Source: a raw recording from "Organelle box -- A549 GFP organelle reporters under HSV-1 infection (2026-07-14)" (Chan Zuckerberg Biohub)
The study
Live A549 human lung adenocarcinoma cells, each well carrying one GFP-tagged organelle marker, are left uninfected or given mCherry-tagged herpes simplex virus 1 at MOI 3 and filmed on a spinning-disk confocal.

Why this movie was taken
It is an uninfected control for the MAP1LC3B marker, one of 18 control fields (wells A4, B4) to set beside 32 infected fields (wells C4, D4). No virus was added here. Top left: GFP-MAP1LC3B, a marker for autophagosomes, as a maximum projection that may not span the cells' whole depth. Top right: label-free phase, one plane. Bottom left: the virus's mCherry channel, one plane. Bottom right: Hoechst (DNA), one plane. Seven frames, at 0, 3, 6, 9, 12, 15 and 18 h after virus was added to the infected wells; 0.351 µm per pixel. Fluorescence is shown with gamma 0.7 and fixed contrast, and the brightest parts can saturate. Bleaching, drift and focus are not corrected. Cells can move, divide or detach unseen between frames. Fields of one well may overlap. The field was not chosen for what it shows.

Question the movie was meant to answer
Without virus, do the MAP1LC3B signal, the cells and their nuclei change over 18 h, and if so how?

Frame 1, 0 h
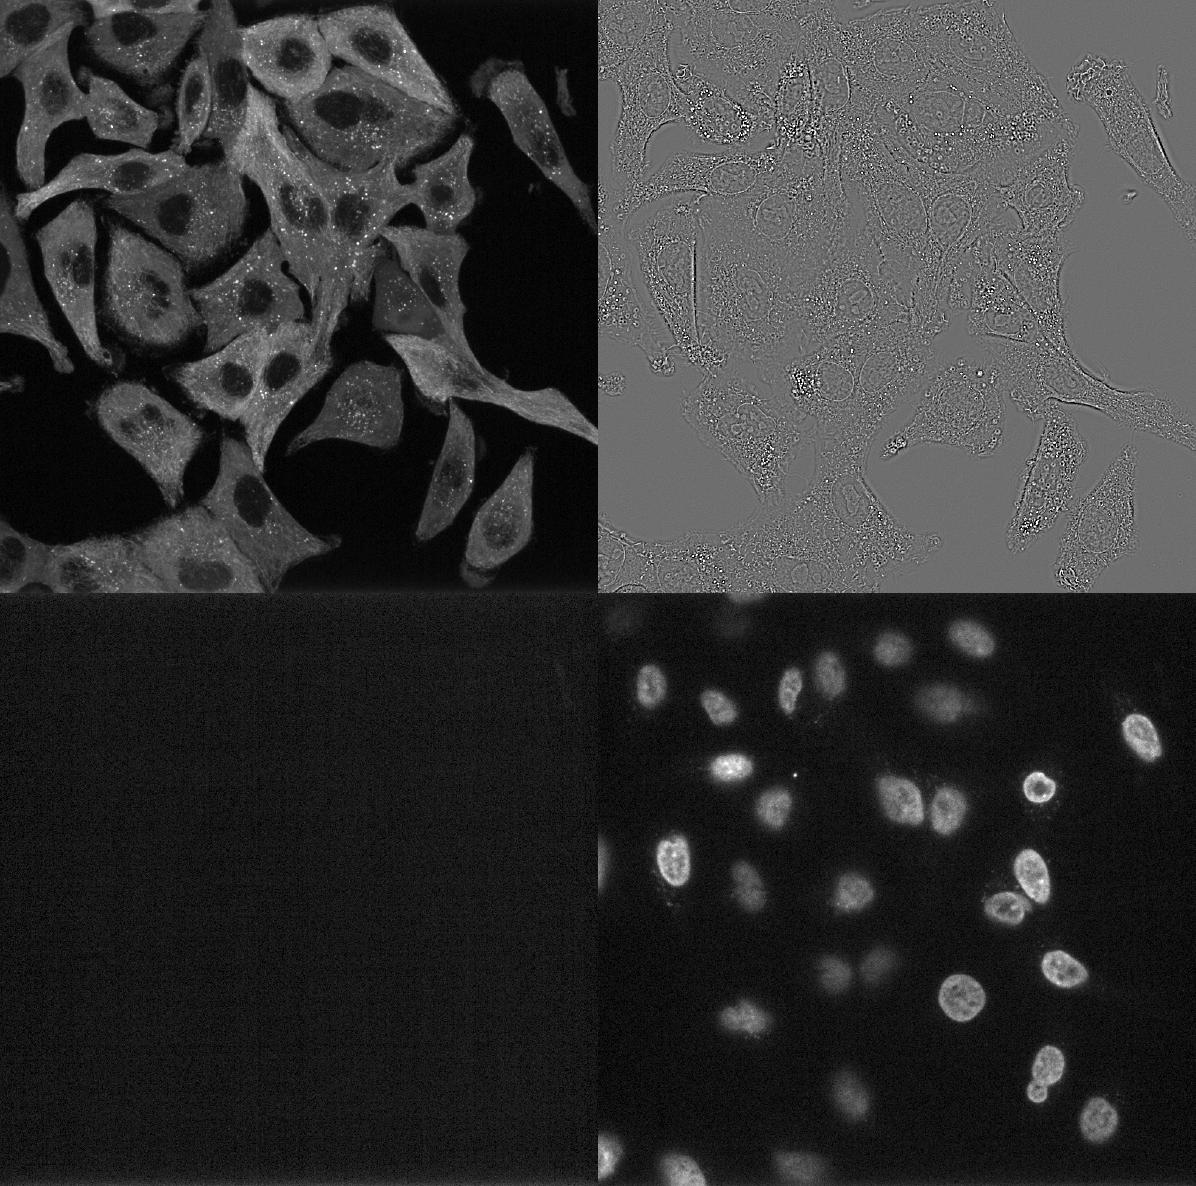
These A549 lung carcinoma cells carry GFP-MAP1LC3B, which reports the state of LC3. Soluble LC3 spreads through the cytosol. When autophagy begins, LC3 is joined to phosphatidylethanolamine on forming autophagosomes, which appear as puncta until they fuse with lysosomes. HSV-1 has been reported to restrain this pathway, although in several cell types basal autophagy largely persists during infection (PMC4403807), so these virus-free cells show how much LC3, cell shape and nuclei change on their own.

At the start, the cells look healthy and attached, forming a loose patchwork with spindle-shaped, probably migratory cells at its open edges. LC3 is mostly diffuse and largely excluded from nuclei, with scattered small puncta in most cells, consistent with basal autophagy. One dim, low-expressing cell is the exception: its nucleus is brighter than the cytosol around it. Puncta number differs between neighbours, as does diffuse brightness, probably reflecting uneven expression and cell thickness. A snapshot cannot tell new formation from slow clearance. Fine fibres in several cells, clearest in the elongated ones, may be LC3 associated with microtubules, its namesake partner.

Nuclei are mostly smooth and oval, and none is obviously mitotic. One spindle cell has a small DNA body beside its nucleus, probably a micronucleus or bleb, and another nucleus is notched. Dimmer, blurred nuclei probably lie outside the single Hoechst plane. The cells show no mCherry signal, as expected without virus.

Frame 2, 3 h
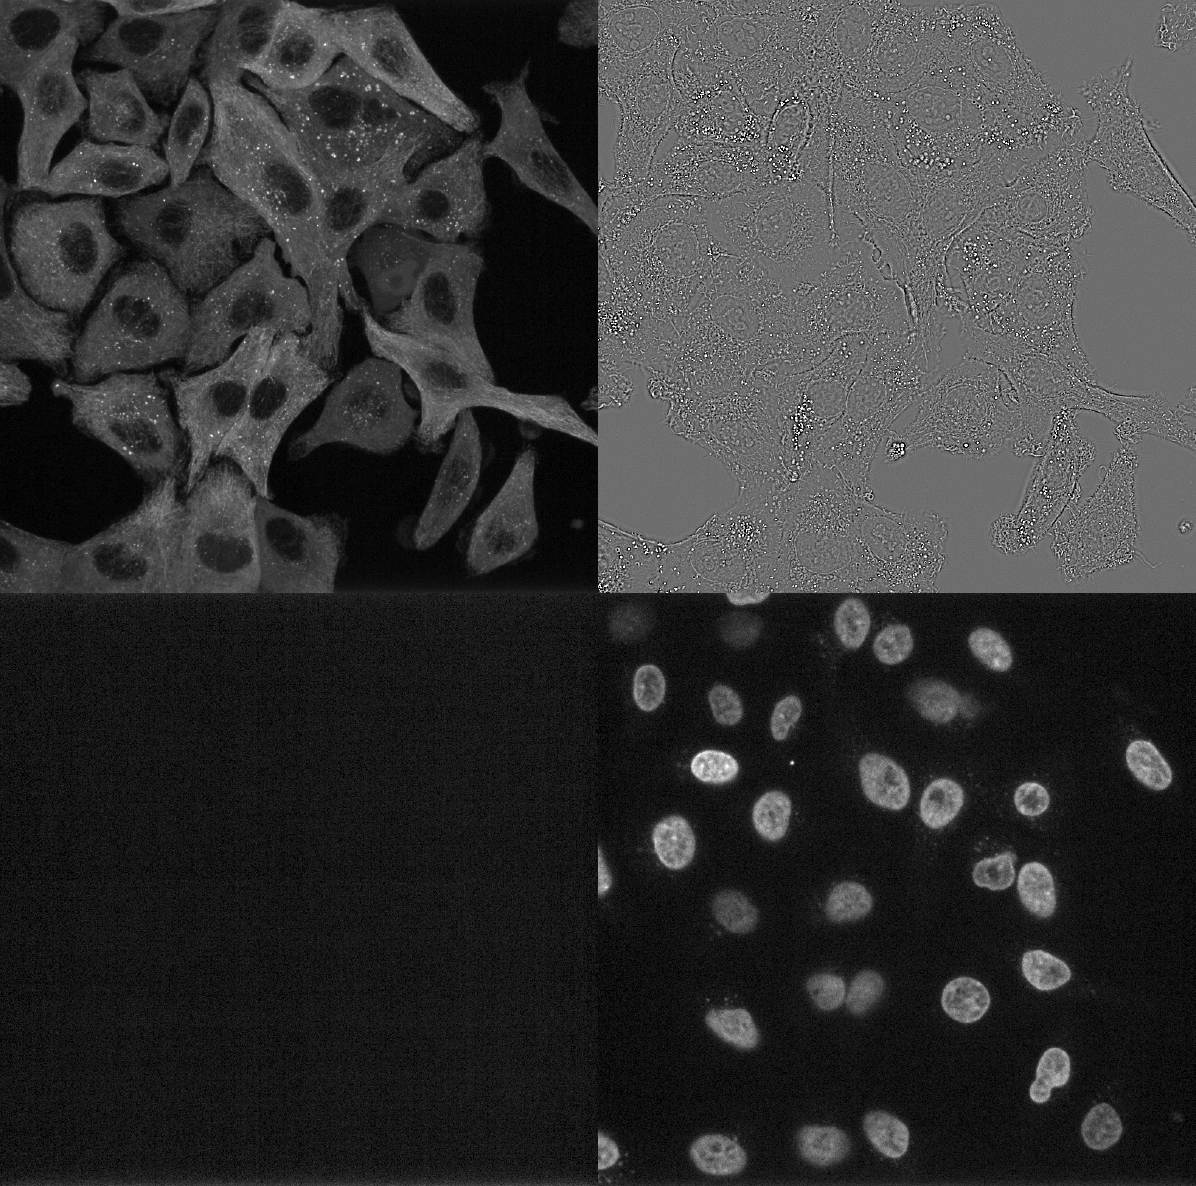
The cells are spreading and rearranging while autophagy appears to stay basal. Between 0 and 3 h, several spindle-shaped cells on the left become broader and polygonal, and neighbours narrow the gaps between them. Probably the cells are still settling and extending lamellae after plating or handling.

Small LC3 puncta become sparser in several central cells, whereas the large cell near the top now carries fewer small and more large, bright ones. Puncta there may have fused or swollen into amphisomes or autolysosomes, but altered formation or clearance could also explain this. The fibres look clearer in more cells, as if LC3 lies along microtubules in flatter cytoplasm, though sharper focus may contribute.

In that large cell, small LC3-poor bodies beside the nucleus overlap faint DNA, suggesting nuclear lobes or micronuclei. The spindle cell's DNA body still abuts its nucleus, and the notched nucleus is now rounder. No division or death is visible, and mCherry remains absent.

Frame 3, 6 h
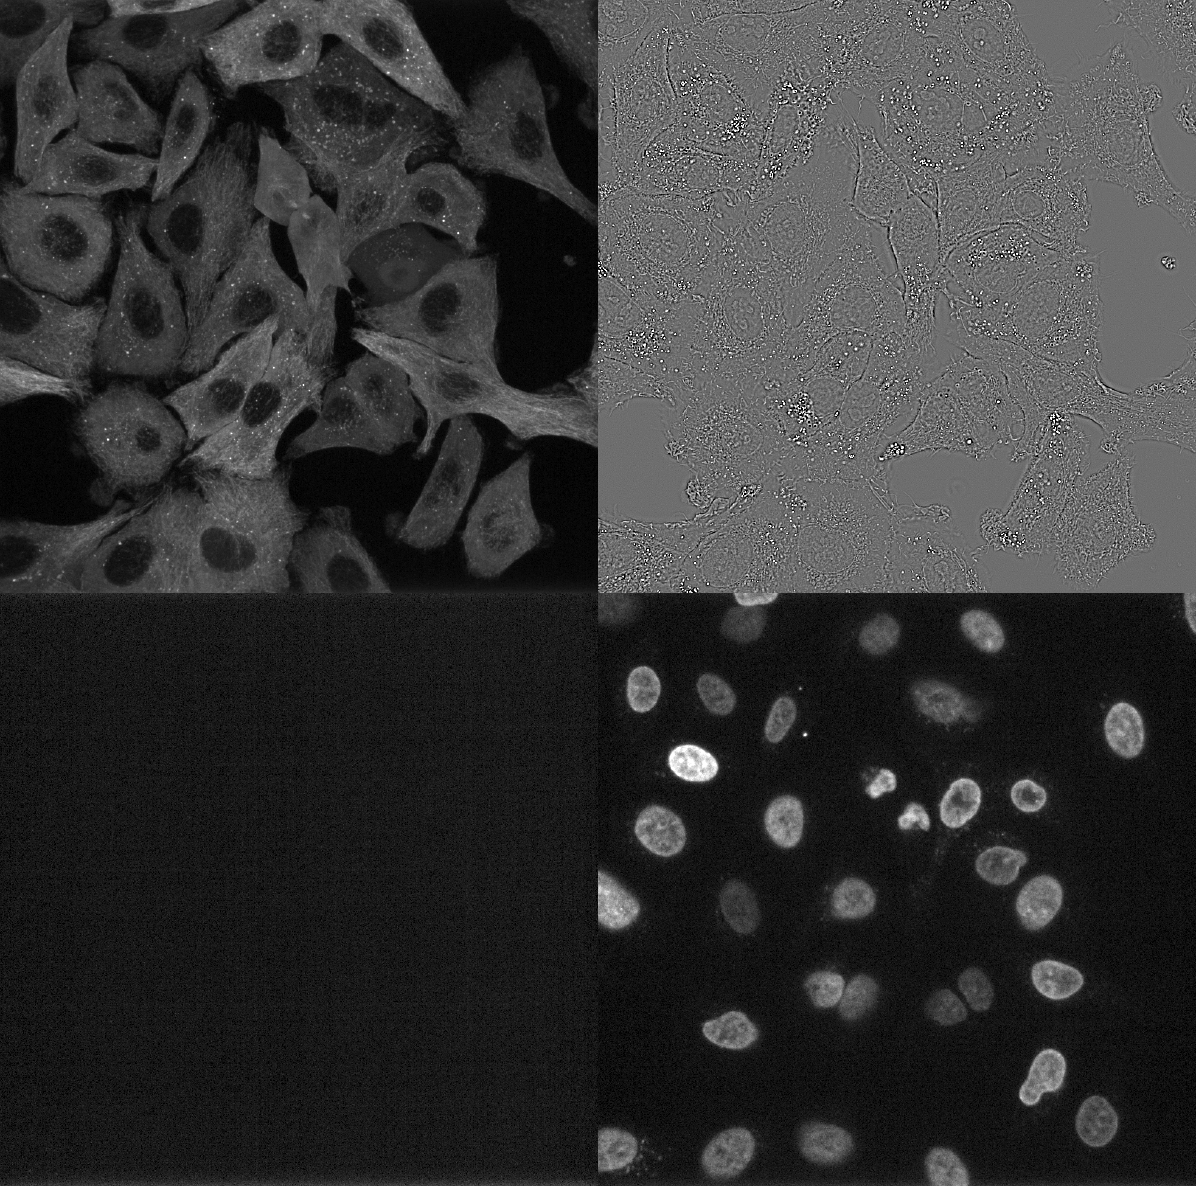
The uninfected cells are cycling: two divisions appear to have occurred since 3 h. The long central cell and its large oval nucleus have been replaced by two small cells joined at a narrow neck. Their paired nuclei are compact, bright and irregular, so these are probably daughters in late telophase or early G1, with chromatin still decondensing. LC3 is smooth in them, with few puncta and little nuclear exclusion, plausibly because the pools mixed when the nuclear envelope broke down. Lower in the patch, one round nucleus has given way to two smaller, smooth, dimmer ones, suggesting an earlier division; whether cytokinesis finished is unclear.

The large upper cell has lost most of its big LC3 bodies and keeps finer puncta. Fusion with lysosomes, whose acid quenches GFP, could explain this, as could dispersal. Elsewhere LC3 remains basal, and mCherry absent.

The spindle cell's DNA body now joins its nucleus through a broad neck, favouring a nuclear lobe over the micronucleus suggested earlier.

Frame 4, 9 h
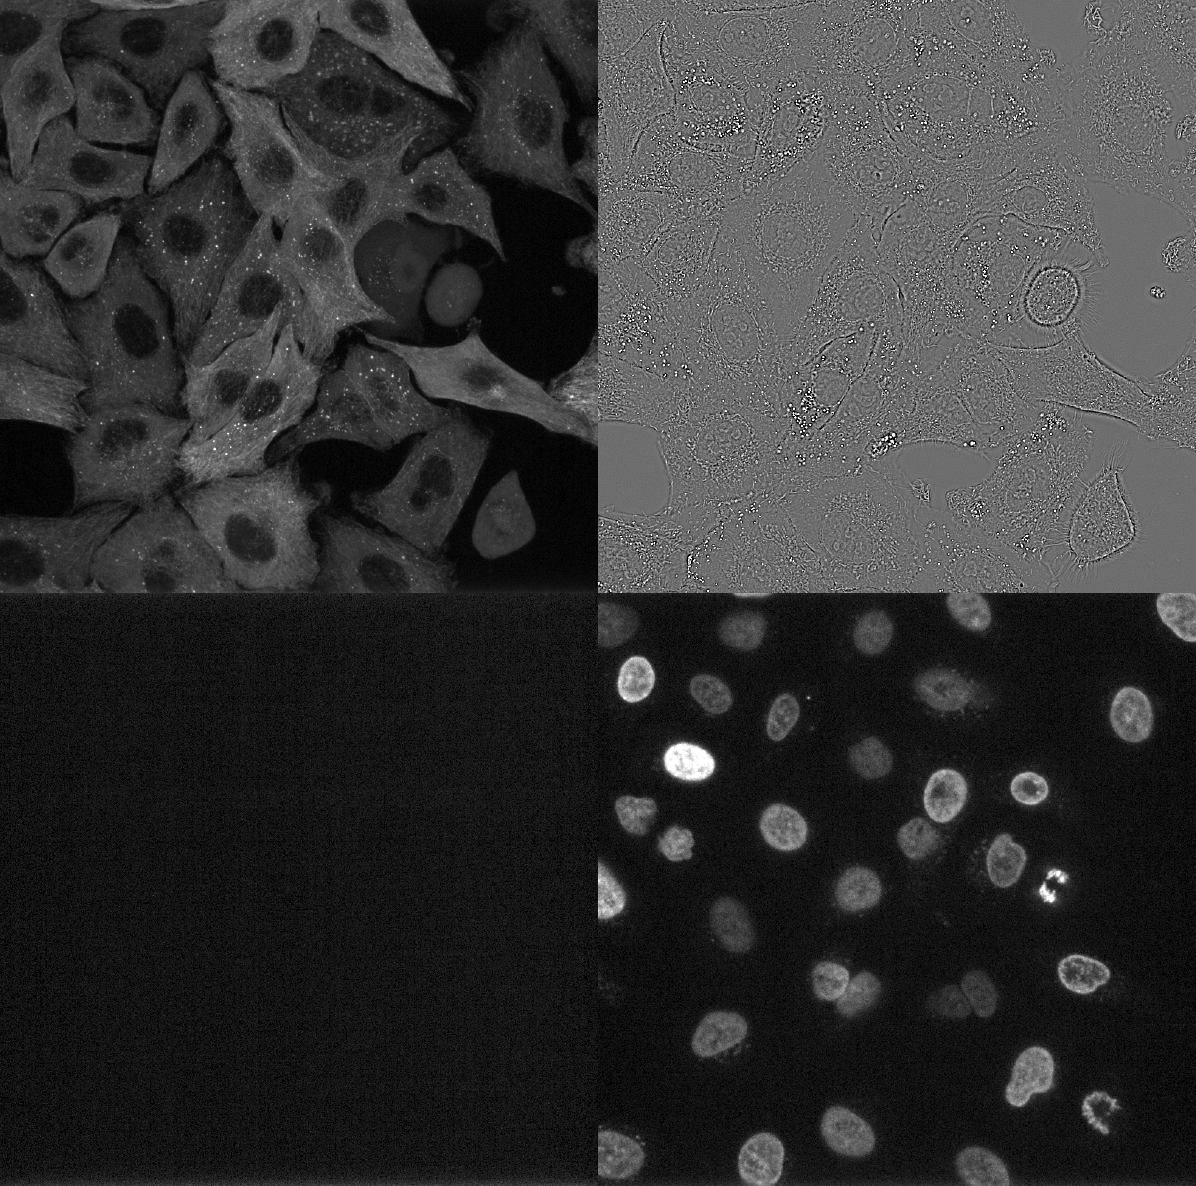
The uninfected population keeps cycling, with three cells now in mitosis. Beside the dim low-expressing cell, a polygonal cell has rounded up, its chromosomes condensed into a broken ring, probably prometaphase. The isolated lower-right cell has retracted onto fine retraction fibres around a similar open ring. In both, LC3 is smooth, with few puncta and no dark nucleus, as expected once the nuclear envelope opens. A bright spindle cell is probably earlier, in prophase: its chromatin is condensed into strands inside an intact nuclear outline, and its nucleus is still LC3-poor. Its LC3 fibres converge on a bright juxtanuclear focus, probably the centrosome gathering a mitotic aster, which strengthens the microtubule interpretation. At the left edge, a large cell has been replaced by two small ones with irregular nuclei and a clear gap between them, probably recent daughters.

The daughters seen at 6 h have spread, their nuclei have rounded, and LC3 is again depleted from nuclei while puncta return, supporting pool mixing at mitosis. Brighter puncta also appear in some interphase cells, notably around the lower pair of nuclei, where a fine edge now partly separates the two cells. Autophagosome formation may have risen there or clearance slowed, but puncta density across the field does not rise, so this is local. The large upper cell's bigger bodies remain scarce. mCherry remains absent.

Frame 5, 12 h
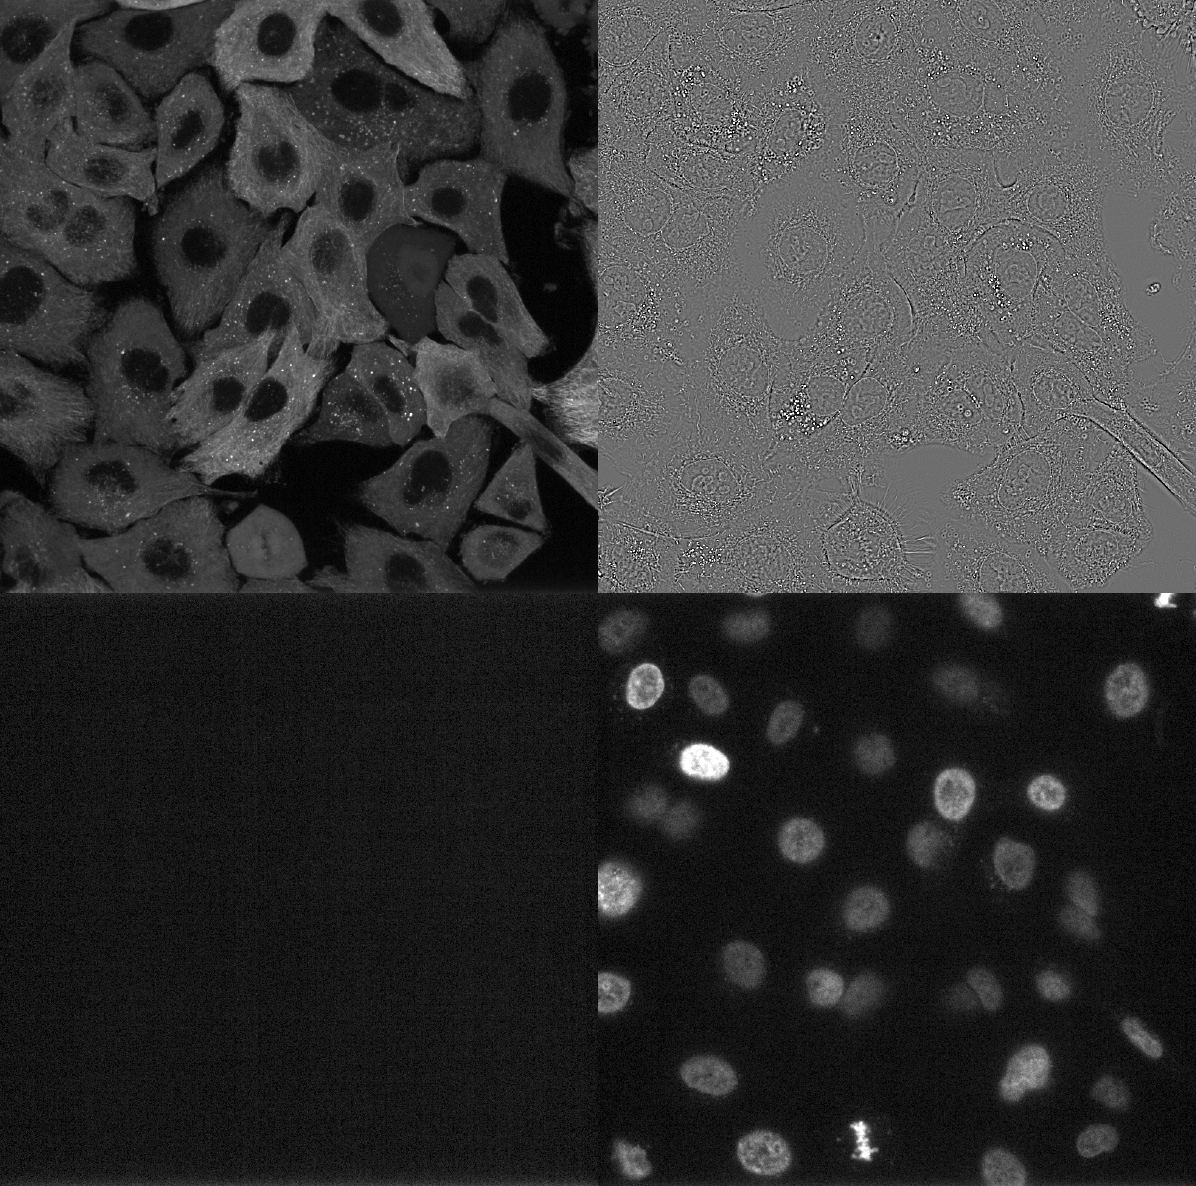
The uninfected cells keep dividing, and all three mitoses seen at 9 h appear to have finished. The lower-right cell is now two separate, attached cells. Beside the dim cell, the condensed ring has given way to two smooth, apposed nuclei in flattened cytoplasm with a fine edge between them, so cytokinesis has probably separated these daughters. In place of the prophase spindle cell lie two smaller nuclei in separate cells, probably its daughters. LC3 is again depleted from the nuclei beside the dim cell and puncta are present in the lower-right cells, so the mitotic LC3 pattern reverses within 3 h.

Not every division may have held. The left-edge daughters, parted by a clear gap at 9 h, now share one outline, with no LC3 or phase boundary between their nuclei. Their furrow has probably regressed before abscission, leaving one binucleate cell, although tight overlap could hide a boundary.

A bottom cell has rounded onto retraction fibres with a metaphase plate and smooth LC3, and condensed chromatin appears at the upper-right edge.

Puncta move in opposite directions in different cells: they thin out in one left-of-centre cell, while the lower pair gains more. Their density across the field is unchanged since 9 h, so this looks like cell-by-cell fluctuation, not sustained autophagy induction. mCherry remains absent.

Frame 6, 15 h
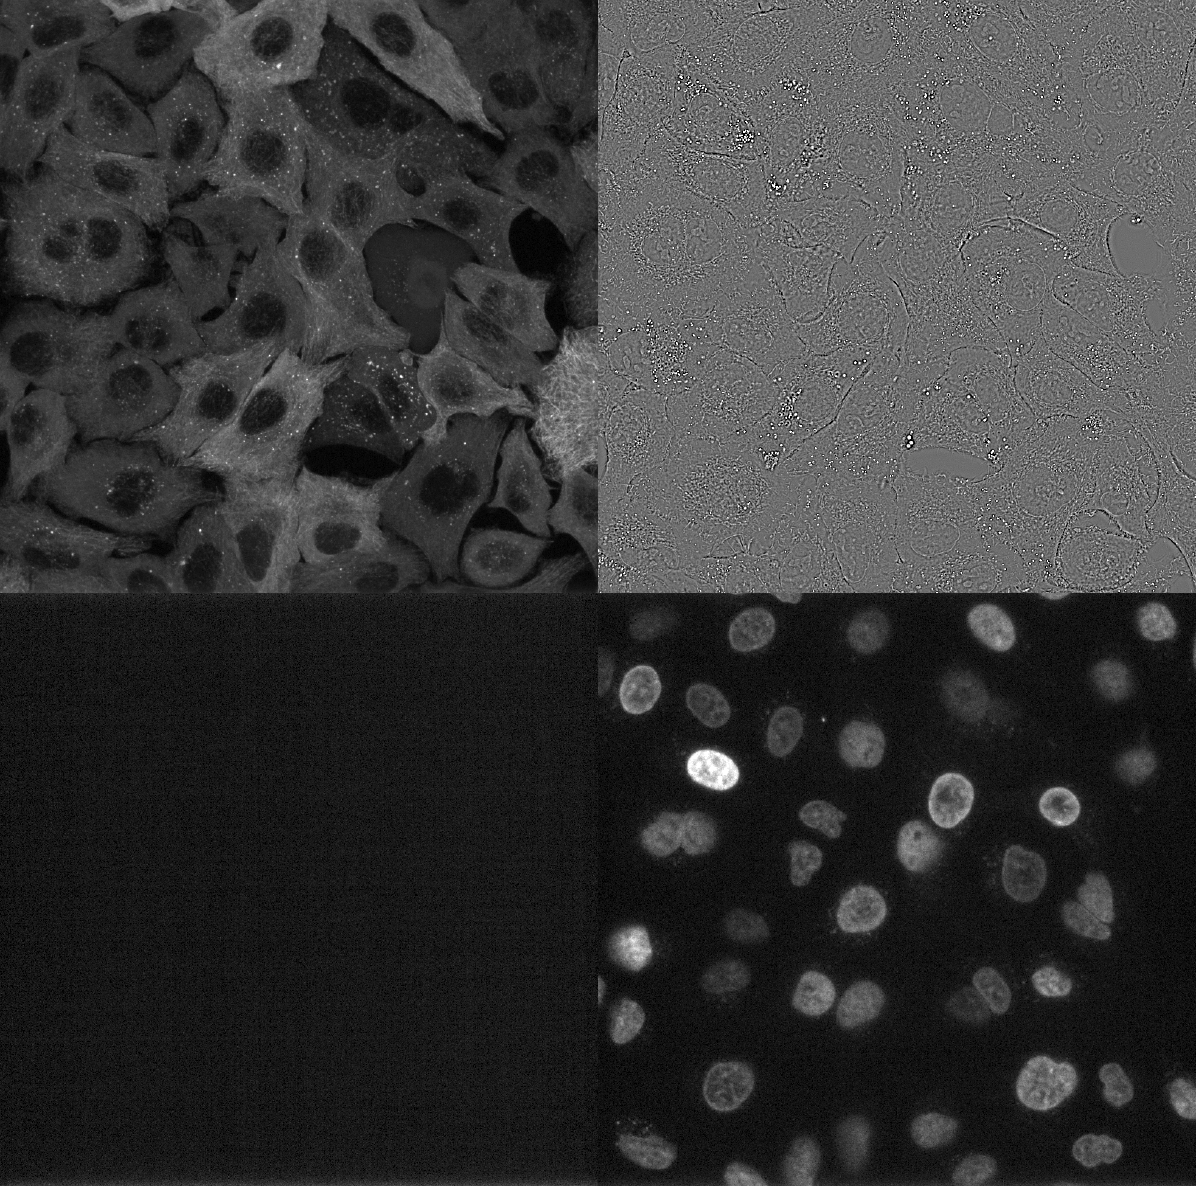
The uninfected cells keep proliferating and now nearly fill the field. The bottom metaphase cell has probably completed division: two flattened, attached cells with interphase nuclei lie where it rounded up, their LC3 again excluded from nuclei. Left of centre, a large spread cell with one round nucleus has given way to two small cells. Their compact, indented nuclei and smooth, nearly punctum-free LC3 suggest very recent daughters, matching the earlier post-mitotic pattern. Below and left, a second nucleus beside what was a single one may mark another division, though migration is possible. No condensed chromosomes are visible now.

The left-edge nuclei, which sat in two separate cells at 9 h, still share one apparent outline, and one ring of granular organelles surrounds them both. This favours a binucleate cell formed when cytokinesis failed.

Autophagy still varies cell by cell, even between sisters. In the lower pair, a thin edge separates two daughters, and the one nearer the open right side holds more large, bright LC3 bodies, perhaps clustered late autophagosomes or slowed clearance, while its sister and most neighbours carry smaller or sparser puncta. LC3 fibres are striking in the right-edge cell, and mCherry remains absent.

